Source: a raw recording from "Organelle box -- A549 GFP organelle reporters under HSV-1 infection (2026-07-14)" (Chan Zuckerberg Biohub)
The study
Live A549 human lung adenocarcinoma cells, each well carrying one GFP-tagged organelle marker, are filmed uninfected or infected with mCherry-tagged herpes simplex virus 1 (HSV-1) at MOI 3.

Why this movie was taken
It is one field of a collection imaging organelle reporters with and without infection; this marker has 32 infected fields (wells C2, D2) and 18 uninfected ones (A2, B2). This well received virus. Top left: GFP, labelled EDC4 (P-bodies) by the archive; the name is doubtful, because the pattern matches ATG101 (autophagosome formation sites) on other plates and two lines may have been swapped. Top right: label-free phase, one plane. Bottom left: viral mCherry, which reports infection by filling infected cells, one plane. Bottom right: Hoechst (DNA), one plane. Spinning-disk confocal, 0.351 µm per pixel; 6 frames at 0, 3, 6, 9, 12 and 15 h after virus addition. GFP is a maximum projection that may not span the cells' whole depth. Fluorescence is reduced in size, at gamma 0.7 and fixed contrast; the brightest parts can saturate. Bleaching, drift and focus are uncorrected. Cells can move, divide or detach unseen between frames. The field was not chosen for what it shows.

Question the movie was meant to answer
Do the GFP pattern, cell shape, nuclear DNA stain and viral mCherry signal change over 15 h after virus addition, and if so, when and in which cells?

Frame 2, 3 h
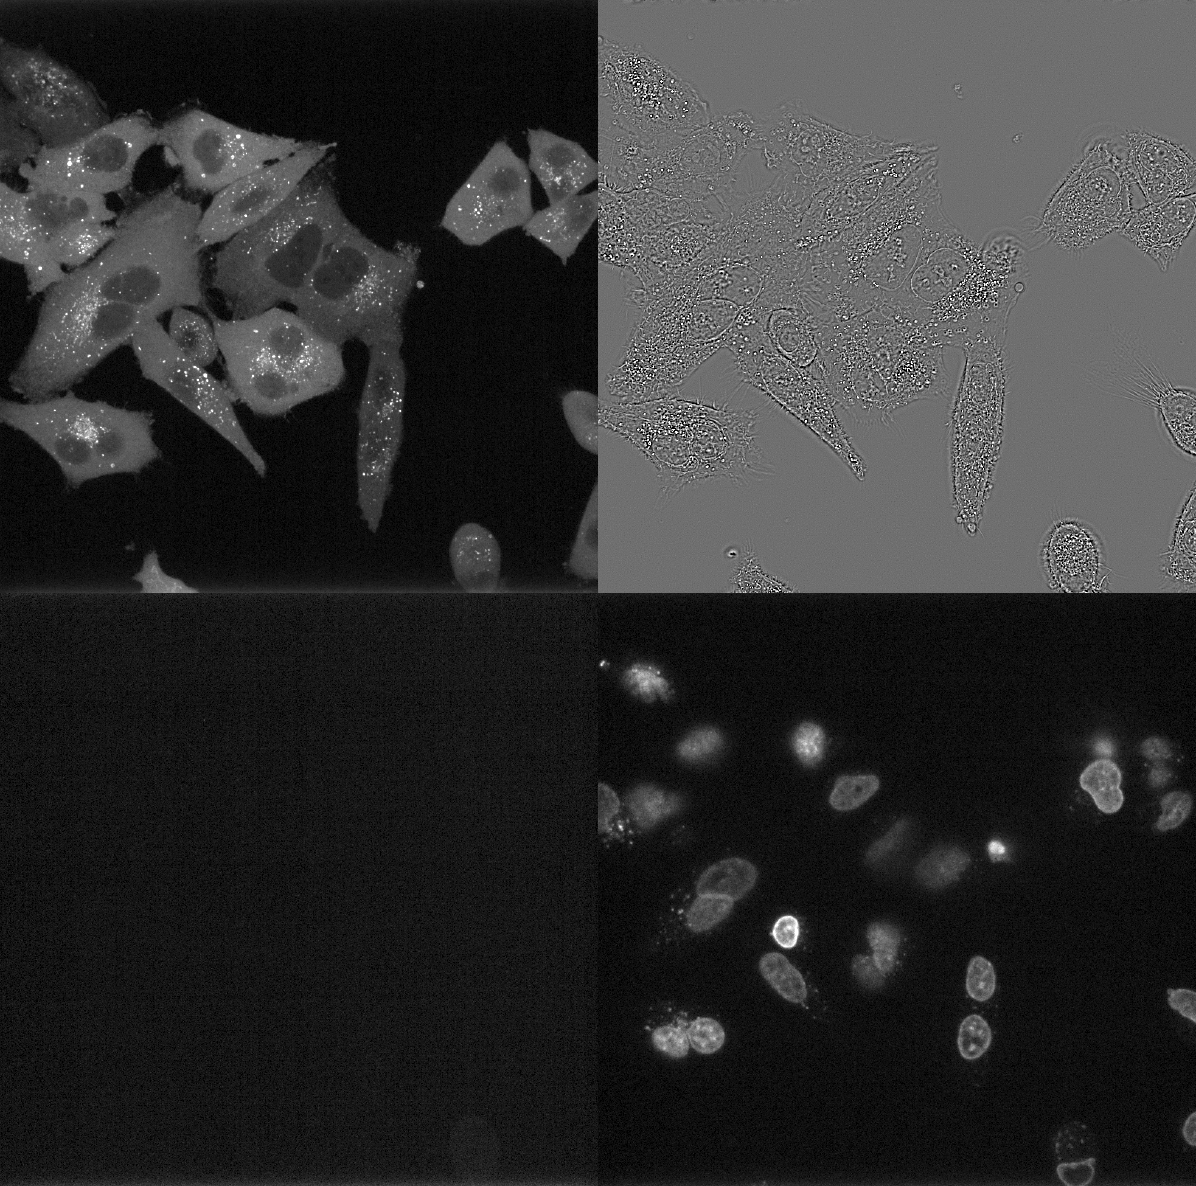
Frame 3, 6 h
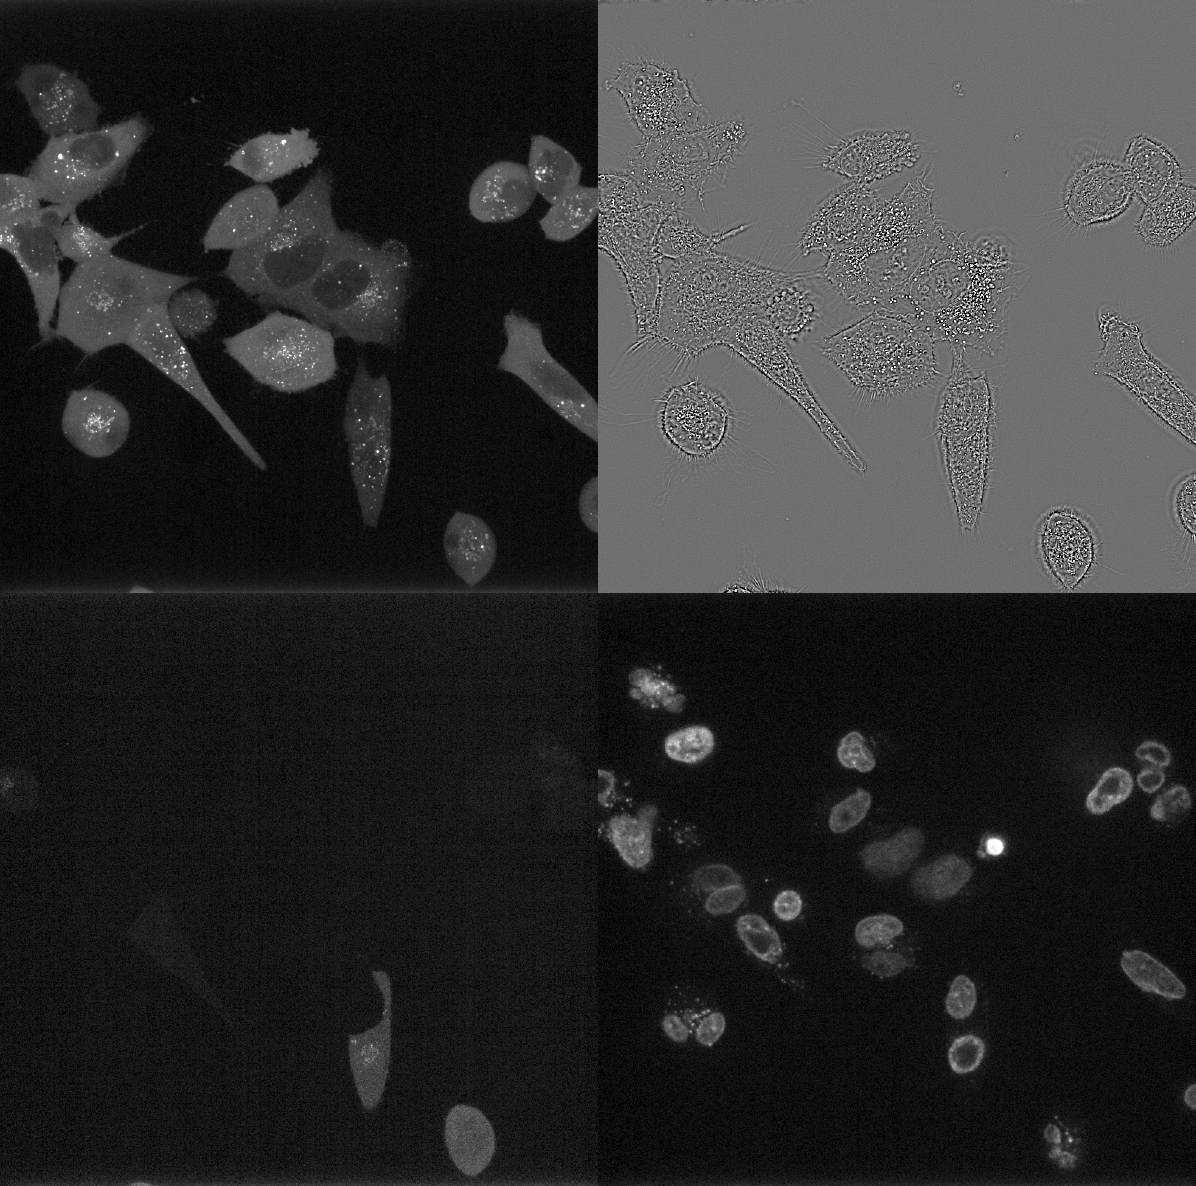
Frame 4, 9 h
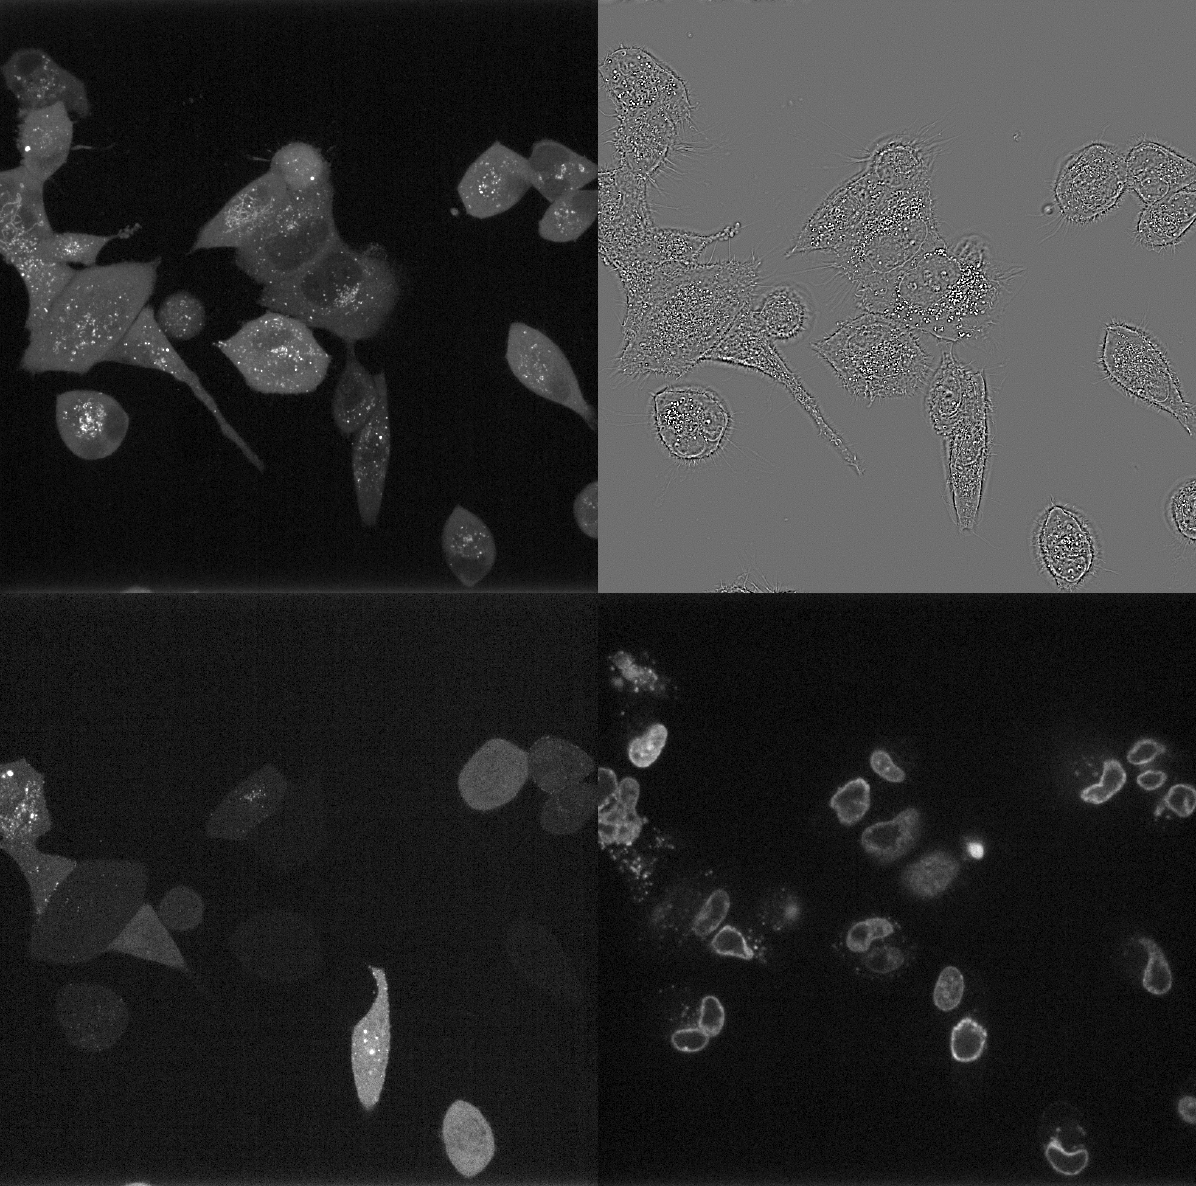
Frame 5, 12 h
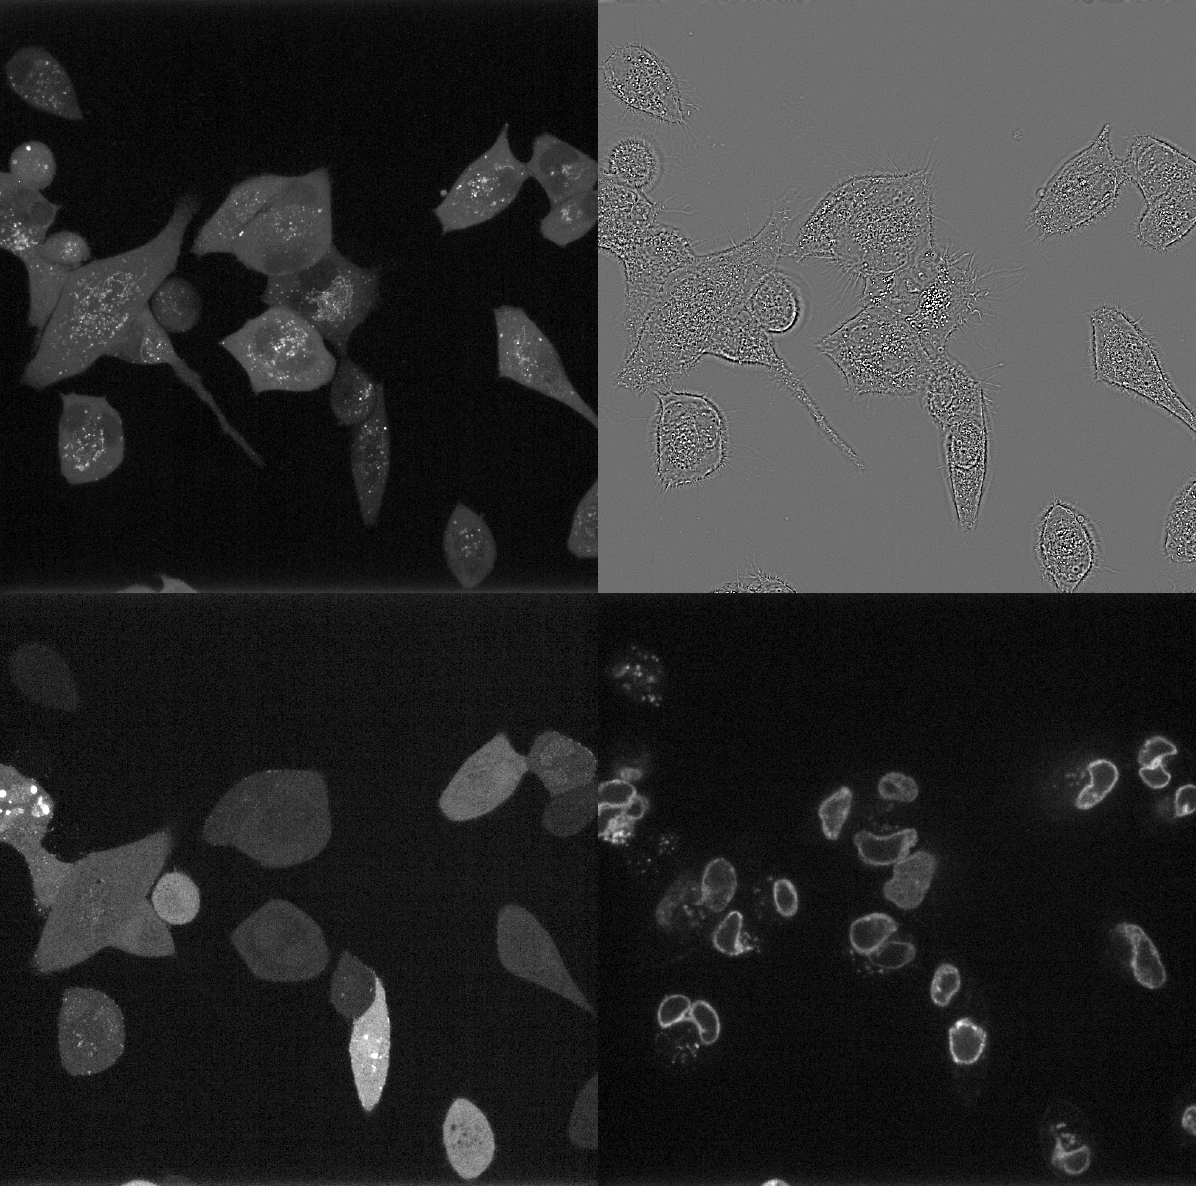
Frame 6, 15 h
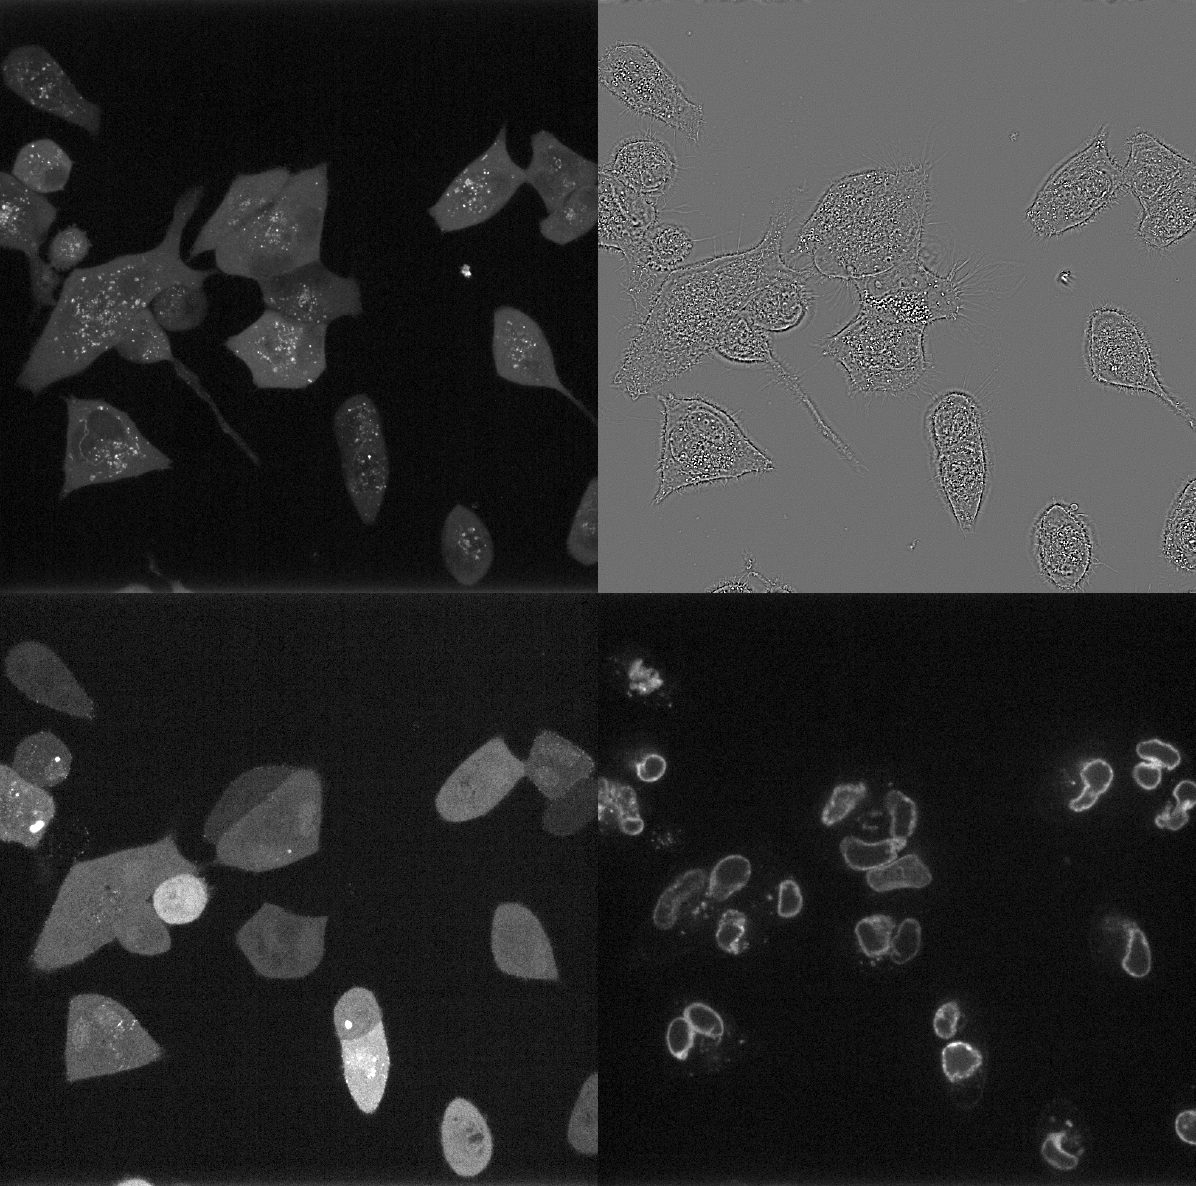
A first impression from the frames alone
The tagged protein shifts from puncta alone to puncta plus threads, in mCherry-positive and mCherry-negative cells. Seen: discrete puncta dominate at 0–6 h. Threads or curved lines appear near nuclei from 9 h, branch most at 12 h, and one borders the binucleate cell's nuclei at 15 h. Established: P-bodies are usually compact droplets, whereas autophagy-initiation sites associate with ER membranes. Inference: threads could be tagged protein on ER or tubular membranes, along cytoskeleton or in nuclear folds, which would favour the swapped-line reading. Their presence in a negative cell suggests a stress response or infection below detection. Loss of bright puncta and crowding in projection could also make a faint network easier to see.

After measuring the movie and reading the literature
Tagged protein forms brief threads in herpes-infected wells
In ten measured human lung cells from four herpes-infected fields, a green-tagged protein that normally sits in dots was also seen along thin threads near the nucleus at 9, 12 or 15 hours, whereas no clear threads were found in 107 late image crops from two uninfected fields; what the threads are and what causes them is untested.

A GFP-tagged protein that is dotted in resting A549 cells also appears along fine threads in HSV-1-infected wells. What the threads are is untested: there are no single z-planes, no second marker and no proof of the tagged line.

The threads themselves are plain. In this field they form tangles in a left-edge cell and the oval cell at 9 h, curls in the large island cell at 12 h and one sinuous line beside a binucleate cell's nuclei at 15 h. Shuffled crops, scored before unmasking, gave clear threads in 4 of 36 late infected crops and none of 72 others, then in 7 of 76 infected and 0 of 71 uninfected crops: eight cells, four of them in this movie. Leaving this movie out, 5 of 84 infected crops (four cells) and 0 of 107 uninfected were clear. I had seen most movies beforehand and infected cells are recognisable, so this is only partly blind. C2_4 gave none in 28 blind crops; its one cell was found by eye. Ambiguous crops occurred in both conditions.

Following six cells shows clear threads in one 3-hourly frame only. GFP excess peaked in the thread frame in eight of ten cells, but not in the left-edge or binucleate cell, and the fringe cell was brighter at 3 h. Fading cytoplasm alone is thus unlikely. The maximum projection remains a concern: it could align puncta in the mesh-like cells, and a network entering or leaving the imaged depth could look transient. It explains long smooth threads poorly.

The first reader's claim of mCherry-positive and mCherry-negative thread cells holds, narrowly. Six of ten were positive and four at background; two of the four are mesh-like, including the only one in this movie (the fringe cell). Two became weakly positive next frame and two did not. Undetected infection and a stress response are both possible, and infected wells are retracted while controls are confluent.

A tubular membrane is the best guess. HSV-1 uses recycling endocytic membranes, and infected CHMP4C-depleted cells show long tubules (the nearest result opened); autophagy proteins can sit on such tubules; cytomegalovirus expands Rab10 tubules. Elongated, branched mitochondria, known in HSV-1 infection, are the main structural rival. A thread pattern favours ATG101 over the P-body protein EDC4 only weakly.

No paper accompanies the record, and my searches found neither protein on threads in HSV-1 infection. What is left as new is brief thread labelling without knock-down in live infected wells. Raw z-stacks, more controls, genotyping and co-imaging would decide.

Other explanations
Likelihoods overlap where a rival is a trigger rather than a structure.
1. Elongated, branched mitochondria carrying tag or autofluorescence, as HSV-1 is known to produce (PMC9262197). For: branched networks, infection. Against: seen in few cells and one sampled frame, sometimes as one isolated thread. About 0.2.
2. Stress, retraction or dying of cells in infected wells, without need of viral gene expression. For: 4/10 thread cells at background mCherry, two still at 0-0.5 in the last measured frame, one rounded. Infected wells are retracted and controls confluent, so cell shape is confounded with infection. Against: undetected infection is possible; two became weakly positive. About 0.35 as a trigger.
3. Projection effect: puncta at different heights aligning, or a pre-existing network entering the imaged slab when a cell flattens or retracts. Long smooth single threads argue against alignment; mesh-like cells (fringe, C2_13 round) could be this. Slab entry could produce the apparent transience and is not excluded. About 0.2.
4. Fading cytoplasm or loss of puncta unmasking a network. For: cytoplasmic GFP falls slightly in 7/9 cells. Against: excess rises in 8/10, and later, dimmer frames lack threads. About 0.07.
5. mCherry bleed-through. Against: background-mCherry thread cells and correlation near zero, though mCherry is one plane. About 0.02.
6. Microtubules or nuclear folds. Not tested; curling and branching fit poorly. About 0.08.

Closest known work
Nearest: PMC8262985 (opened, passages). Same: HSV-1, long thin tubules near the nucleus in a minority (about 25%) of cells. Differs: CHMP4C was depleted, cells were fixed at 12 h, the label was transferrin receptor. Left as new: threads of an ATG101- or EDC4-labelled protein without knock-down, in live cells, visible for one 3-hourly frame.
PMC5891424 (opened, passages): ATG9A, ATG16L1 and LC3 on SNX18-induced recycling-endosome tubules. Differs: overexpression, no virus, no ATG101 in the passages read.
PMC11760598 (opened, passages): Rab10 tubular membranes early in cytomegalovirus infection. Differs: other virus family, fixed cells, progressive rather than brief.
PMC9262197 (opened, passages): HSV-1 mitochondria elongated and branched; Golgi membranes tubular early, punctate late. Differs: other labels, no brief recruitment.
PMC7948757 (not opened; abstract): reporter HSV-1 for staging organelle changes.
No search hit reported ATG101 or EDC4 threads in HSV-1 infection; hits were judged by title and opening unless opened.

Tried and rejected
Three automatic thread detectors responded to crowded puncta and nuclear rims at 0 h and in a control, so they were discarded. The first per-cell mCherry run printed nothing and was redone in two parts with slightly different background regions. One thread-width value rests on too few pixels and is not used. 'Threads precede mCherry' as a rule is rejected: 6/10 thread cells were already positive. 'Branching is greatest at 12 h' as a progression is not supported: different cells show threads at different frames (4, 4, 2 at 9, 12, 15 h).

